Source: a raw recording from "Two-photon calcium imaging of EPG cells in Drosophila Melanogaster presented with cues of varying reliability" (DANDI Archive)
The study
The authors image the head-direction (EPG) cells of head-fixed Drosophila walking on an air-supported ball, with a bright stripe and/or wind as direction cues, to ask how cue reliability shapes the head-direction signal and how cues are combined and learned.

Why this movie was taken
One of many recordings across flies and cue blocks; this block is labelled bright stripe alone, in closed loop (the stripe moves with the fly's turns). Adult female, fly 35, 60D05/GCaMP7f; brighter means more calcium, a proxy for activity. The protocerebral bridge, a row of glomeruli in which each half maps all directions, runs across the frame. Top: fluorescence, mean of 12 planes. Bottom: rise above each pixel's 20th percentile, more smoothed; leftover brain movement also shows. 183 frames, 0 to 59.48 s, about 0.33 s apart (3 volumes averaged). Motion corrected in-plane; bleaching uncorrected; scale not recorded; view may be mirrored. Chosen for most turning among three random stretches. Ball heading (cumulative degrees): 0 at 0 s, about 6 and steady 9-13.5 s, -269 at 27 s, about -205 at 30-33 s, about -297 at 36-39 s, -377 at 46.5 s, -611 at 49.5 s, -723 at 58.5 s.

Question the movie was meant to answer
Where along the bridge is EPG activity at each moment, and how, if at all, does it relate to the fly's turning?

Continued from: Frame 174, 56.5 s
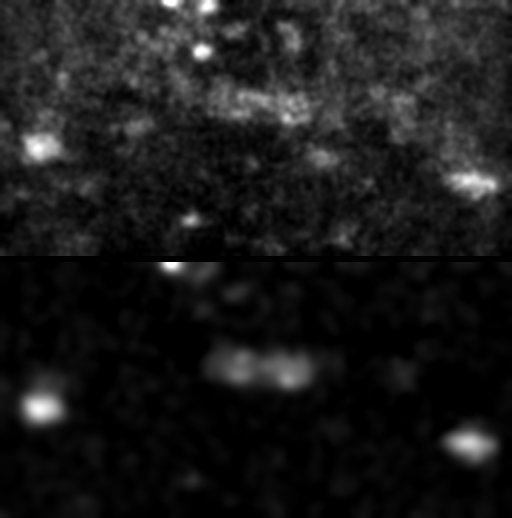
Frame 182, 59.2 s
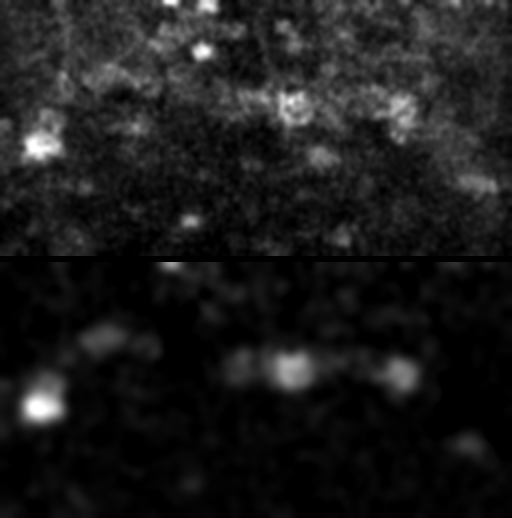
The EPG network settles onto the wrapped position as the old estimate fades. The first half's lateral-end glomerulus stays the brightest site from 56.5 s to 59.2 s, and its counterpart beside the midline across the bridge persists, dipping only around 58.2-58.5 s. The pre-wrap sites lose ground: the opposite outermost glomerulus drops by half within 0.3 s, flickers back at 57.5 s, then fades steadily to about a quarter of its 56.5 s level, while the first half's medial pair dims. The wrap at 56.5 s is therefore completed, and inhibition has probably silenced the cells on the old side of the seam. Heading goes from -696 degrees at 57 s to -723 at 58.5 s, so a further slow negative turn fits this.

By 58.8 s matching mid-half sites appear in both halves, weaker than the wrapped bump and stronger across the bridge than in the first half, and they grow slightly by 59.2 s. The cells between them and the wrapped bump stay mostly quiet, so this resembles a separate, competing site more than a smooth slide, though a fast step ahead is possible.

Heading near -723 degrees is almost exactly two laps from the start, and both sites were among the active glomeruli at 9-13.5 s, when heading was about 6. The stripe may thus be recruiting cells at the offset the fly used then.

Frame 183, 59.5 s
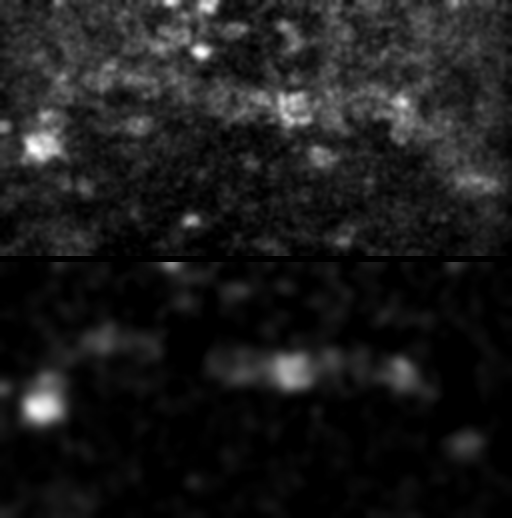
The EPG network ends the recording with the wrapped heading estimate dominant in both bridge halves. The first half's lateral-end glomerulus and the one beside the midline across the bridge keep almost the same calcium level, and the pre-wrap sites stay weak. The matching mid-half sites stop growing and dim slightly on both sides, though one step this small could be flicker. The challenge near the early offset has therefore not taken over. Inhibition from the established bump may be holding it down, but a takeover just after the recording is equally possible.

Over the whole minute, EPG activity usually moved in register across the two halves and followed the fly's turning in direction. It shifted one way in negative turns, the other way in the positive turns near 3-8, 27-29 and 40.5-42 s, and largely stayed put when the ball was still. The gain and offset were less reliable. The bump followed the turns almost one for one from 4.5 to 18 s, at about half gain from 18 to 36 s, held still through much of the turn at 42-46 s and then jumped. Self-motion and the stripe probably both steered it, but this closed-loop block cannot separate them.

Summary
EPG cells carry one ring-shaped heading estimate, copied as one calcium bump into each bridge half. In other work, recurrent excitation and inhibition hold it, P-EN neurons shift it during turns (PMC5440168), and visual input anchors it. Here both bumps began mid-half, made a small excursion with a turn near 3 s, slid about a glomerulus the other way by 9.5 s, held while the fly was still, and were back at the 3 s glomeruli by 16.3 s. The bump then advanced until 27.5 s, slipped back by 30.1 s, and advanced again by 35.6 s. It made a brief excursion back at 39-42 s. Around 45.8-46.7 s it spread out, then left for mid-half sites, probably by wrapping, and moved on until 50.0 s. It wrapped again at 56.5 s and stayed there. At 59.5 s the wrapped sites (one lateral end and the glomerulus beside the midline opposite) dominate, the pre-wrap sites are weak, and weaker mid-half activity lies ahead of the wrapped bump.

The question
The movie answers this largely. Location is clear whenever the bump is compact: mid-half at 0 and 16.3 s; medial in one half and outermost in the other at 35.6 s; the wrapped arrangement at 59.5 s. It is ambiguous around 45.8-48.4 s, when extra sites are active.

Bump direction follows turning. In at least 16 of the 22 intervals of 1.5 s with more than 15 degrees of turning, the bump moved the way expected, negative turns one way and positive turns the other. When heading was steady (9-13.5, 30-33 and 36-39 s) the bump held its place within less than half a glomerulus. Negative turns moved the bump the same way in this fly's stripe-plus-wind block. Size is less faithful. Travel was about one for one from 4.5 to 18 s, taking a glomerulus as 45 degrees, but about half that from 18 to 36 s, so the offset slid by more than 100 degrees. Outside the 45.8-48.4 s jump it then stayed roughly stable, and near two full laps the dominant bump had not regained its starting position. Heading samples 1.5 s apart prevent measuring delay, and closed loop cannot separate vision from self-motion.

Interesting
1. The estimate sometimes moved through multi-site states. At 46.7-48.4 s activity at the wrap sites accompanies the mid-half bumps, and 59.5 s again shows extra sites. The first came after the bump had held for about 4 s while heading moved well over 100 degrees. These could be competing estimates, with the stripe pulling on a lagging bump, or calcium decay and averaging. Confidence is moderate for the pattern, low for competition. Faster imaging of the ellipsoid body, with sudden stripe jumps, would test this.

2. The end glomerulus outshone its medial counterpart in either half: one side at 35.6 s, the other at 59.5 s. This argues against a fixed left-right bias and may reflect EPG number, sensor expression or depth. Confidence is moderate. Normalising to a calcium-independent marker across flies would help.

3. Gain changed within a minute: bump travel was only two to two and a half glomeruli between 0 and 36 s, for nearly 300 degrees of rotation, although the turns of 4.5-18 s were followed well. Weak anchoring with occasional resets is possible. Confidence is moderate for the lost gain, low for its cause, since uneven glomerulus spacing makes angles approximate. Continuous heading and stripe position, compared with darkness, would test it.

